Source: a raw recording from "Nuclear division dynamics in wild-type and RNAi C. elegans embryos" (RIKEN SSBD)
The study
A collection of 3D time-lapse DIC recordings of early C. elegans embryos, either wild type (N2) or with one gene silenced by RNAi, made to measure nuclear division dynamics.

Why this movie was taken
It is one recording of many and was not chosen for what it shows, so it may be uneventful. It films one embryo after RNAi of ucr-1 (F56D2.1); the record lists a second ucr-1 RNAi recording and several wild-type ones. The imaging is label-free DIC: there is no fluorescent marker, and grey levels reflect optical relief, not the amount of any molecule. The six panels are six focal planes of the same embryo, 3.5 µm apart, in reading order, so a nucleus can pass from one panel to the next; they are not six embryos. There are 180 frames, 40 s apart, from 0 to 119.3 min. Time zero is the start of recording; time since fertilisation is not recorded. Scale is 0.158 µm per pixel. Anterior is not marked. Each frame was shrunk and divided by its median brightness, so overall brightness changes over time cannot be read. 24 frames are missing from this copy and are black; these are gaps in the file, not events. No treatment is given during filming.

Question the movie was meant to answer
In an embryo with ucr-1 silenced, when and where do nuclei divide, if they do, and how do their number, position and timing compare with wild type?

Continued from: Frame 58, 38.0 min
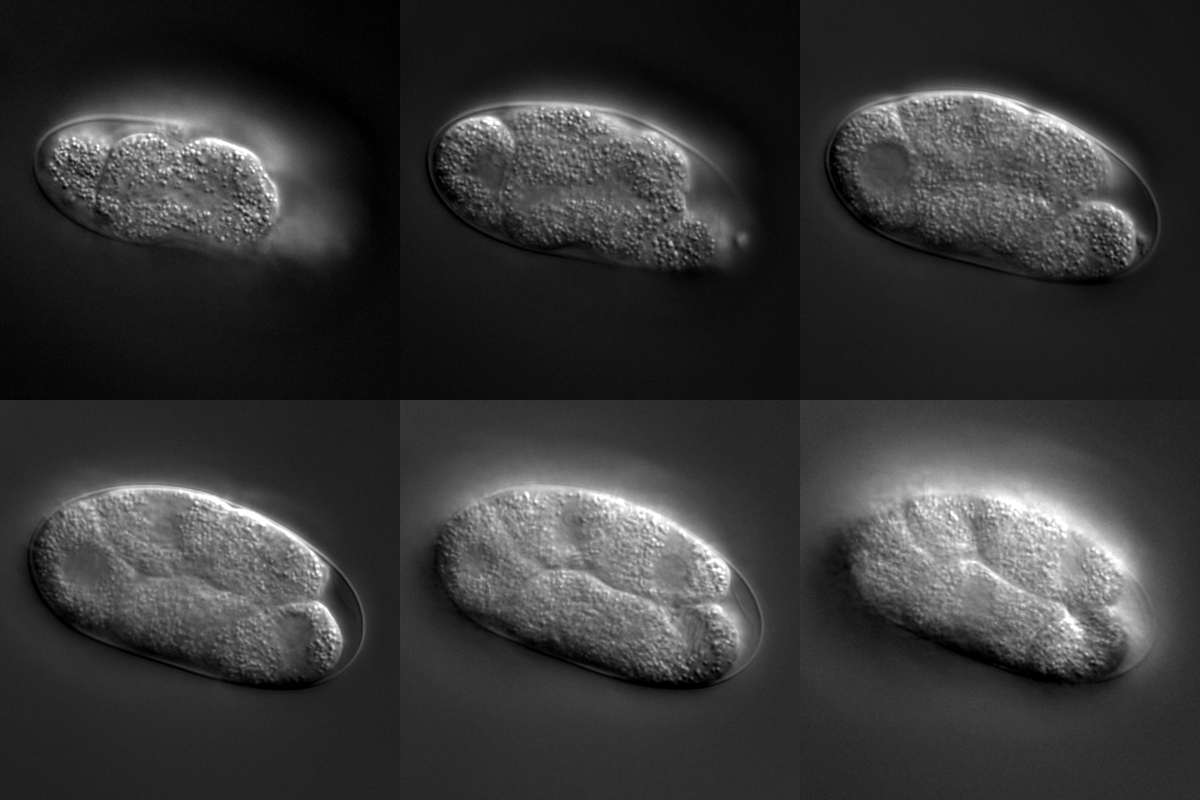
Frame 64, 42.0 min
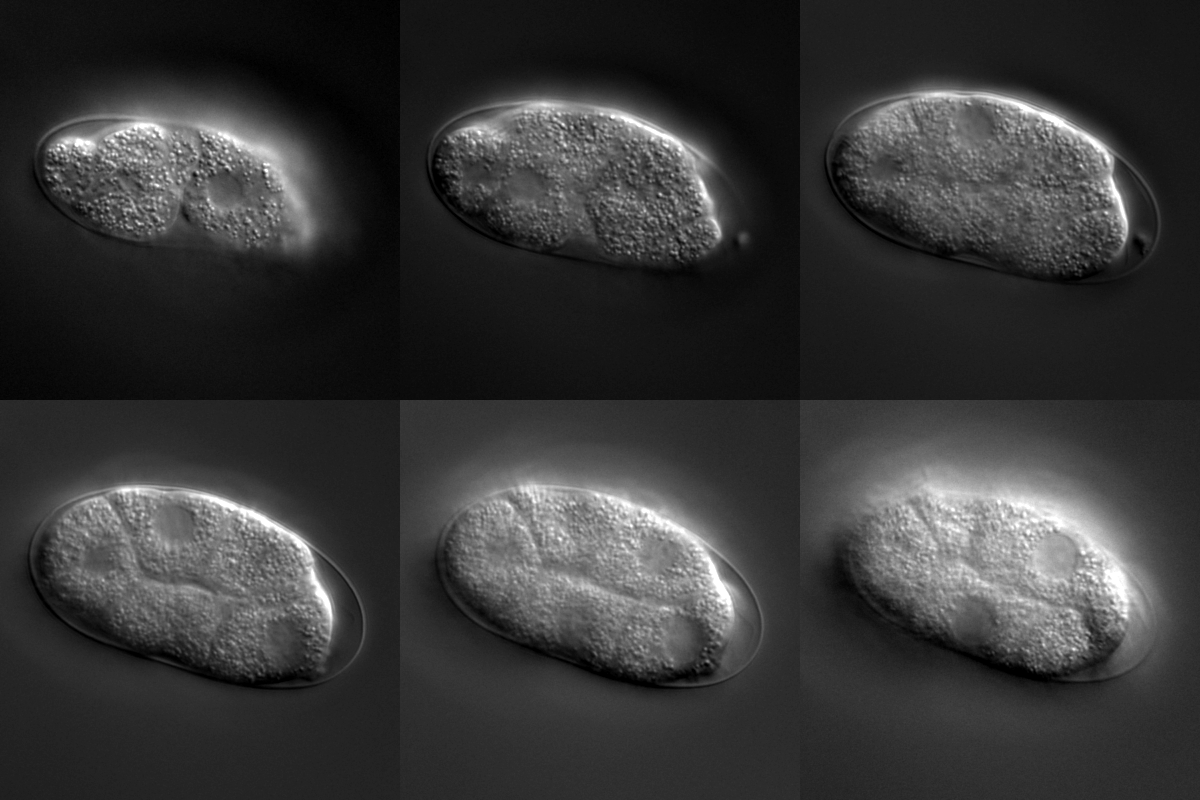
EMS has finished dividing into MS and E, bringing the embryo to seven cells, and P2 is now well into mitosis. The shallow notch deepened from both sides by 38.7 min, and a continuous boundary separated the daughters by 40.0 min. MS, on the anterior side, has since re-formed a round nucleus near the upper focal face. E's clear nucleus lies slightly deeper, next to P2.

Four nuclei are now growing in the AB granddaughters at deeper planes. Their clefts have flattened, and the two anterior cells form a nearly smooth front, probably because cortical tension falls after mitosis and contacts spread.

P2's nucleus was smooth at 40.0 min, shrank by 40.7 min and lost its outline by 41.3 min. At 42.0 min its clear zone is narrow but runs through four focal planes, roughly 10 µm, so the spindle has probably lengthened through the depth, as in anaphase. P2 bulges into the uppermost plane beside E; no completed furrow is visible. Its envelope broke down about five minutes after that of EMS, consistent with wild-type order and no obvious ucr-1 RNAi arrest.

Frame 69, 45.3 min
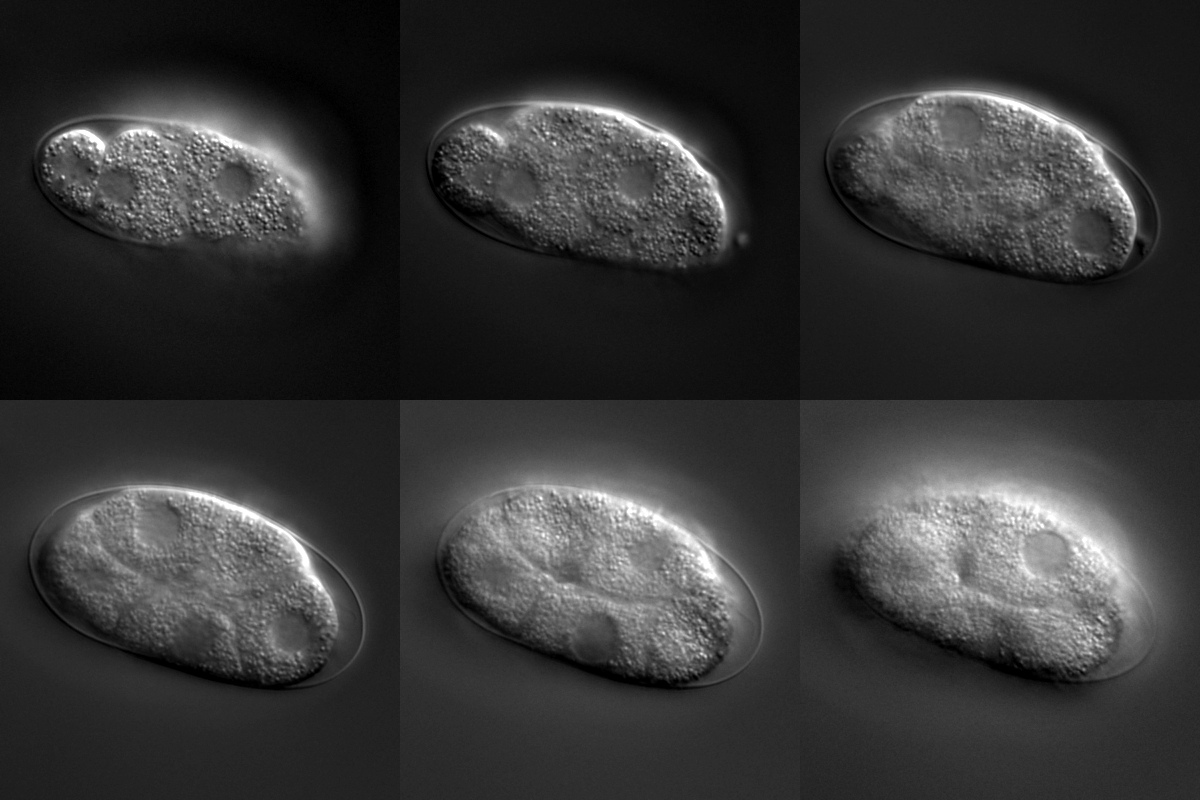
P2 is dividing, probably into C and the germline precursor P3, bringing the embryo to about eight cells. Its upper part pinches into a small, round lobe by 42.7–43.3 min and then stands behind a deep cleft beside E. The rest of P2 fills the posterior end in deeper planes. P2's division axis therefore runs largely through the depth, as its spindle did at 42.0 min. The small lobe next to E is likely P3, as in wild type, where P2's reversed polarity places P3 against E. Because the new boundary lies nearly parallel to the focal planes, I cannot confirm complete separation.

MS, E and all four AB granddaughters keep round interphase nuclei. E's nucleus and those of the AB cells on one flank rise about one plane, probably through repacking or slight rolling. P2 furrows about five minutes after EMS, without evident ucr-1 RNAi delay.

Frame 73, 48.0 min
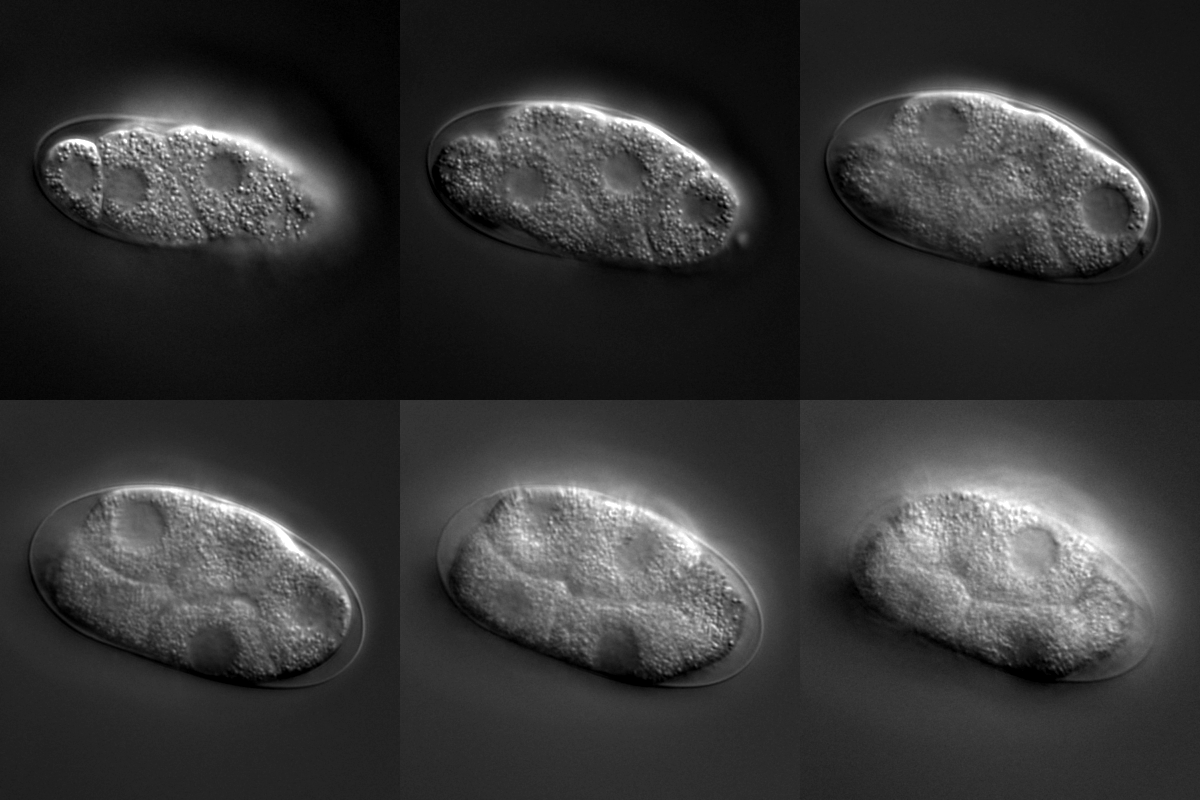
The embryo has most likely reached eight cells, with P2's daughters now back in interphase. The small lobe beside E holds a smooth, round nucleus by 48.0 min. A second clear area, probably C's re-forming nucleus, lies at the posterior end in a deeper plane. Two nuclei in separate parts of former P2 support a completed division, although their boundary is still hard to see. The cleft between probable P3 and E has closed into a straight contact, as expected when mitotic cortical tension falls and adhesion spreads.

MS, E and the four AB cells keep round, sharply bounded nuclei, so none has entered mitosis. One anterior AB cell moves into the anterior gap, its enlarged nucleus rising about one plane, while space opens at the posterior end in deeper planes. The cells are probably repacking, perhaps with continued slight rolling. AB's daughters furrowed about 13 minutes ago, so continued interphase shows no clear ucr-1 RNAi delay.

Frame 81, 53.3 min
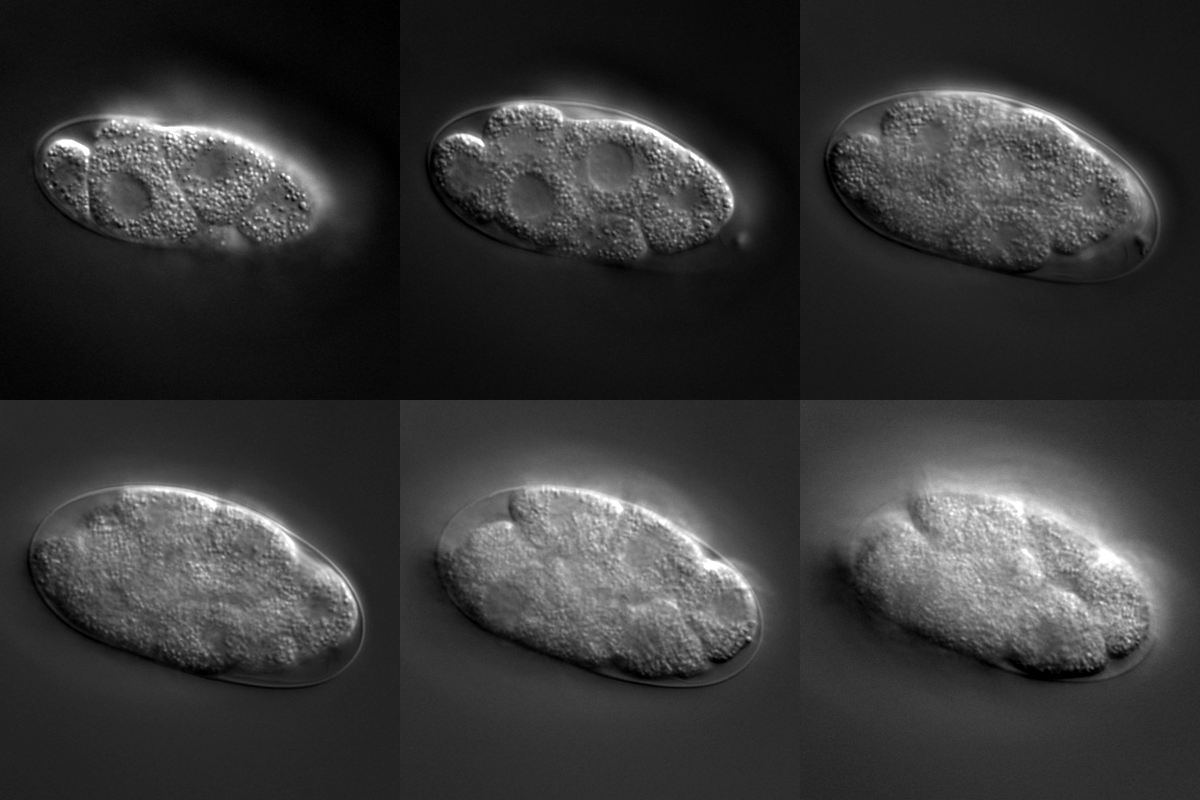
The four AB granddaughters have divided in a near-synchronous wave, probably bringing the embryo to about 12 cells, while MS and E wait. Their nuclei were sharp at 48.7 min. The deepest had faded by 50.0 min, and the others were blurred or irregular by 50.7–51.3 min, consistent with envelope breakdown within a minute or two of one another. By 53.3 min fresh clefts separate rounded lobes along both flanks and at the anterior end, and small clear areas in some lobes are probably re-forming nuclei. Furrowing itself falls in missing frames, and not every new boundary is resolved.

MS and E keep smooth nuclei that have enlarged, so they remain in interphase or early prophase. P3 also appears undivided, and C shows no clear furrow. This AB-first order matches wild type, where these lineages run progressively slower clocks.

Roughly 17 minutes separate these cleavages from the previous AB round. About 33 minutes have passed since AB's own furrow, against about 28–31 minutes in wild-type recordings of the same collection, so this embryo runs slightly slow; temperature or the RNAi could be responsible.

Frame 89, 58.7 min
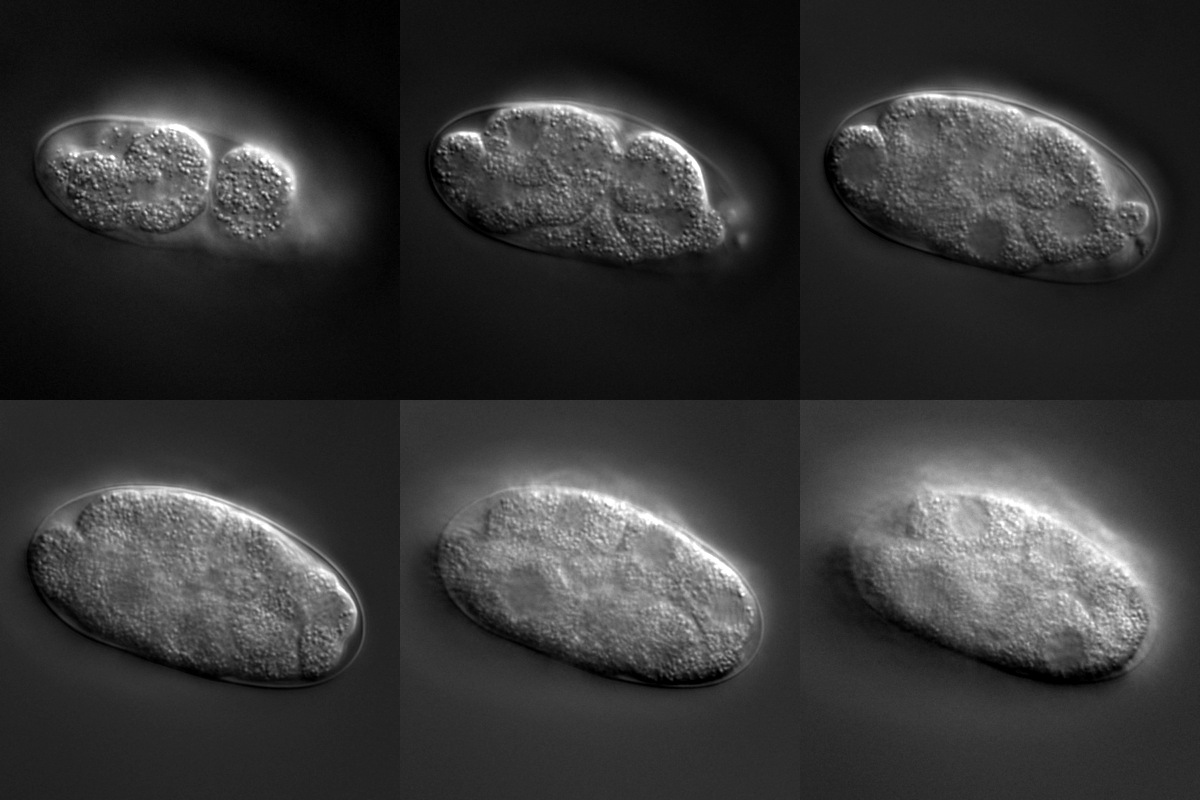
MS has divided and E is following within about a minute, taking the embryo from 13 toward 14 cells. MS's nucleus was clear at 54.0 min, lost its sharp outline by about 55.3 min, and became a granule-free zone stretched along the long axis by 56.7–57.3 min, consistent with a lengthening spindle. By 58.7 min a rounded anterior daughter, probably MSa, stands free beside a new notch; MSp probably lies deeper on one flank, its nucleus not yet visible. The furrowing itself falls in a missing frame.

E kept an oval nucleus at 56.7 min, which became irregular at 57.3 min. At 58.7 min E is drawn out along the long axis, with a clear spindle between two lobes and an indentation between them, so it is in late anaphase and furrowing. The deep cleft on the upper face separates E's anterior lobe from MSa.

The AB daughters flatten together and form distinct interphase nuclei in deeper planes; one settles against the anterior shell. P3 keeps a smooth nucleus, and probable C shows a large one deep at the posterior end.

MS and E furrow roughly 20 and 21 minutes after EMS. AB, then MS, then E is the wild-type order, without arrest.

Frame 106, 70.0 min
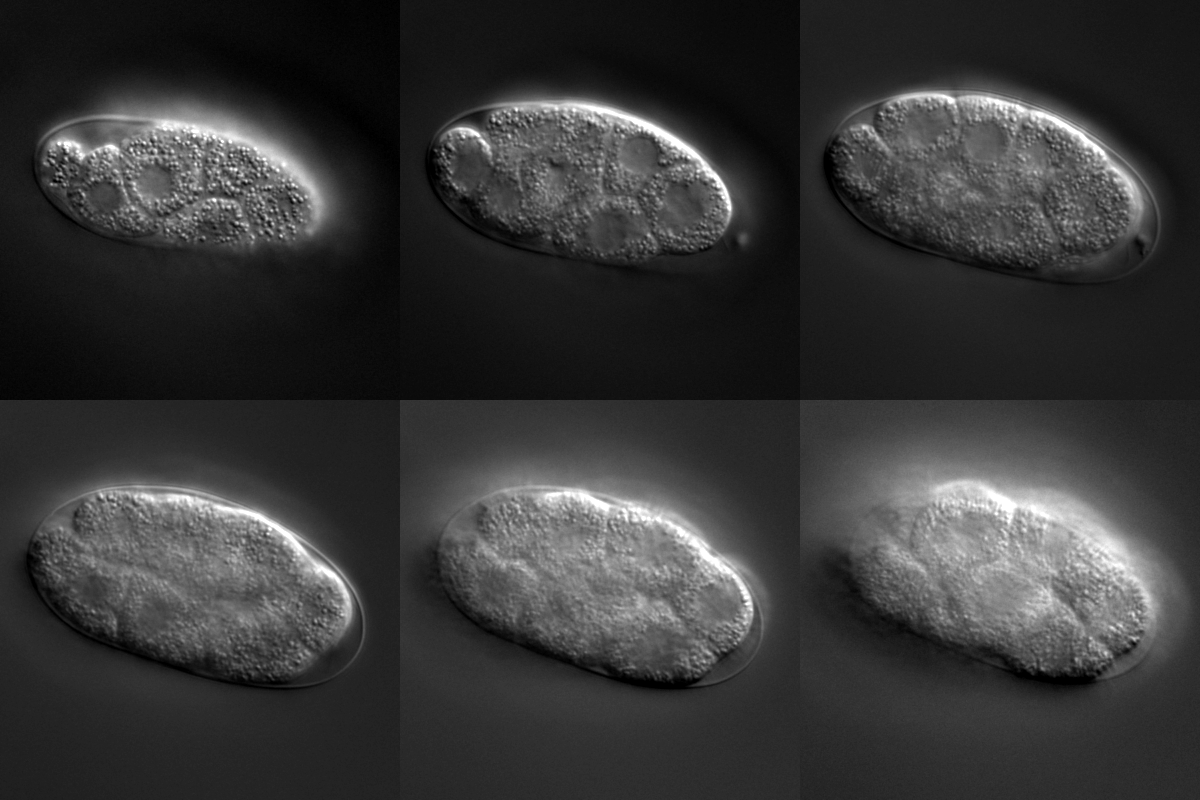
E has divided into Ea and Ep, C has divided after it, and the AB cells are starting their next mitosis, in an embryo of about 15 cells. By 60.0 min a boundary separates the two E daughters on the upper face; Ea's nucleus is already forming and Ep's follows slightly deeper by 61.3 min. MS's daughters now each show a nucleus, one near the upper face and one deeper on the flank by about 62 min, confirming its division.

C's large, deep nucleus loses definition and its clear zone lengthens along the embryo by 62.6–63.3 min. Its margin indents by 64.0 min and a cleft isolates a posterior lobe by 64.6–65.3 min. By 70.0 min two nuclei lie side by side across a new boundary, probably Cp and Ca.

By 70.0 min several deep AB cells have rounded up and lost clear nuclear outlines, suggesting envelope breakdown during the gap since 66.7 min, while nearer ones keep theirs. Probable P3 keeps a smooth nucleus, consistent with its slow germline cycle.

The order AB, MS, E, C, with P3 waiting, is that of wild type, so ucr-1 RNAi leaves lineage-specific clocks intact.

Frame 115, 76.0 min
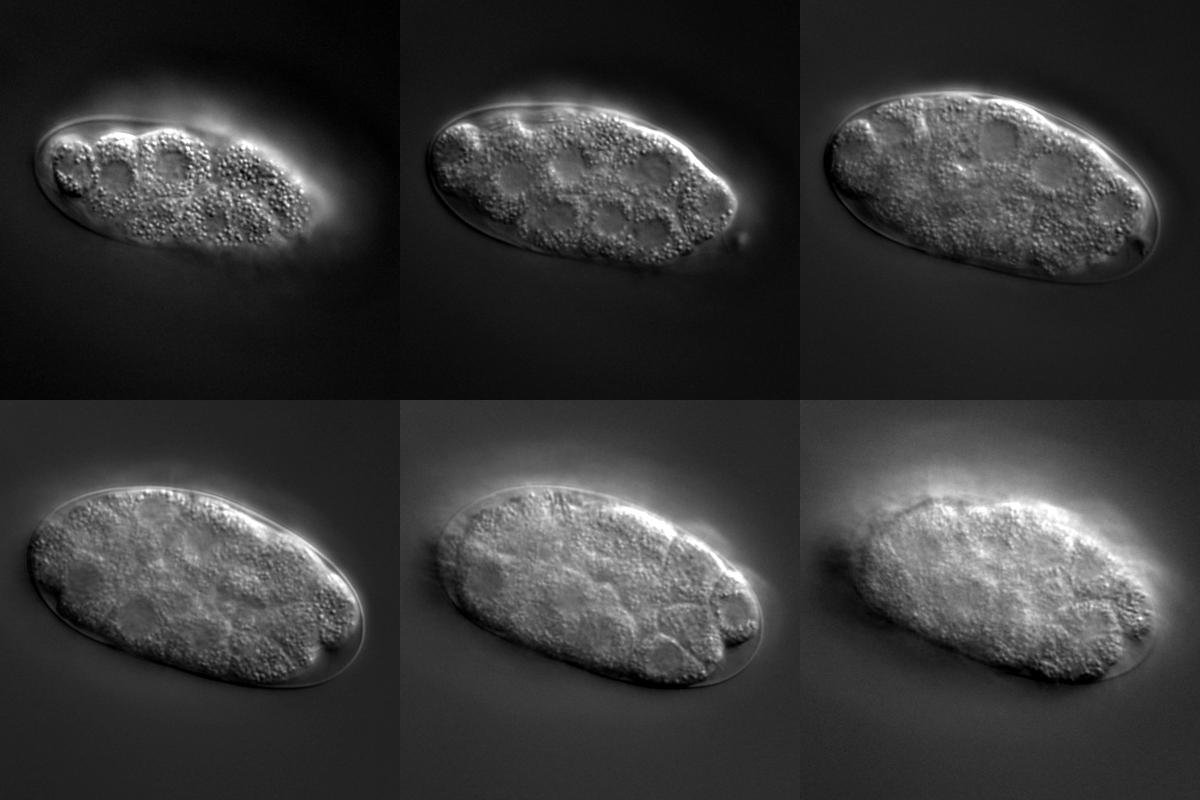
The AB lineage has completed another near-synchronous round, probably from eight cells to 16, and P3 has divided, giving about 24 cells. The entry I suspected at 70.0 min is borne out. One AB cell on the upper face was still intact at 70.6 min, had lengthened by 72.0 min, and was crossed by a new boundary by 72.6 min. Fresh clefts at the anterior end then isolate small cells in the deeper planes. By 76.0 min many daughters hold small, round nuclei, so mitotic exit is well under way.

Ea and Ep keep smooth nuclei throughout, as do probably the MS daughters, showing that their longer cycles persist. At the posterior end, P3's large nucleus fades between 70.6 and 72.0 min, and a clear zone then runs through three focal planes. By 72.6 min a small cell lies on the upper face beside Ep and a larger one beneath it, each with a nucleus by 74.6 min. The upper one is probably the germline precursor P4, the deeper one D. P3 divides about 30 minutes after P2.

About 20 minutes separate these AB furrows from the last, against about 16–18 in wild-type recordings of the same collection: a modest slowing, not arrest.

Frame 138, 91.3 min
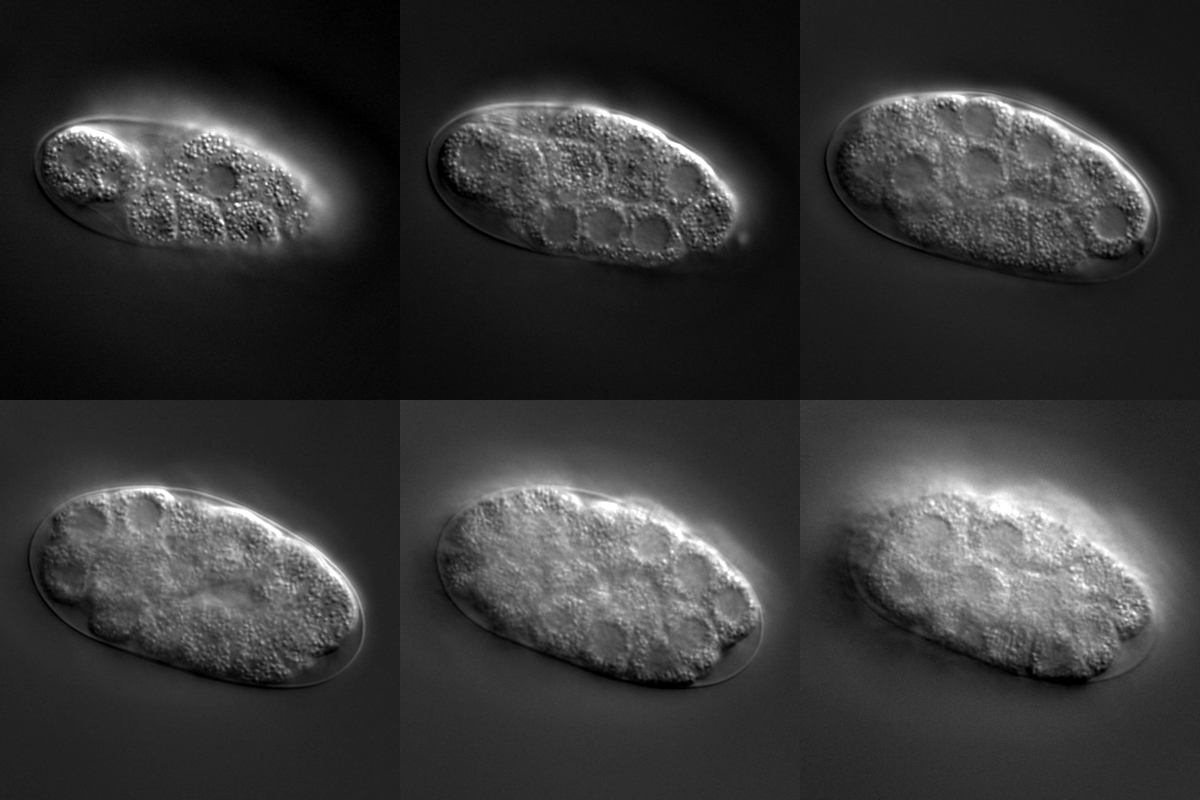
The embryo has begun what looks like gastrulation: the probable Ea and Ep, the gut precursors, are sinking inward from the ventral face. Their nuclei lay in the uppermost plane at 76.0 min, had moved to the second by 81.3 min, and now lie about one plane deeper still, some 7 µm in 15 minutes. A hollow opens above them by 91.3 min, while flank cells keep their nuclei in the second plane, so rolling alone is a poor explanation. In wild type, apical actomyosin contraction draws E cells in and neighbours close over them [PMC3583717]; here I see displacement, not myosin.

Just before this, the anterior ventral cells, probably MSa and MSp, divide. Their clear zones lengthen at 78.6–79.3 min, clefts separate lobes by 80.0–80.6 min, and nuclei enlarge by 82–85 min. That would make about 26 cells, the stage at which gastrulation begins in wild type [PMC3583717]. Two large, deep posterior nuclei, probably Cp and Ca, then disappear together at 88.0–88.6 min, consistent with mitotic entry.

Ea and Ep remain undivided about 32 minutes after E's furrow, consistent with the G2 phase these cells acquire [PMC9641140]. Most resolved AB nuclei are still in interphase. ucr-1 RNAi has not prevented this onset.

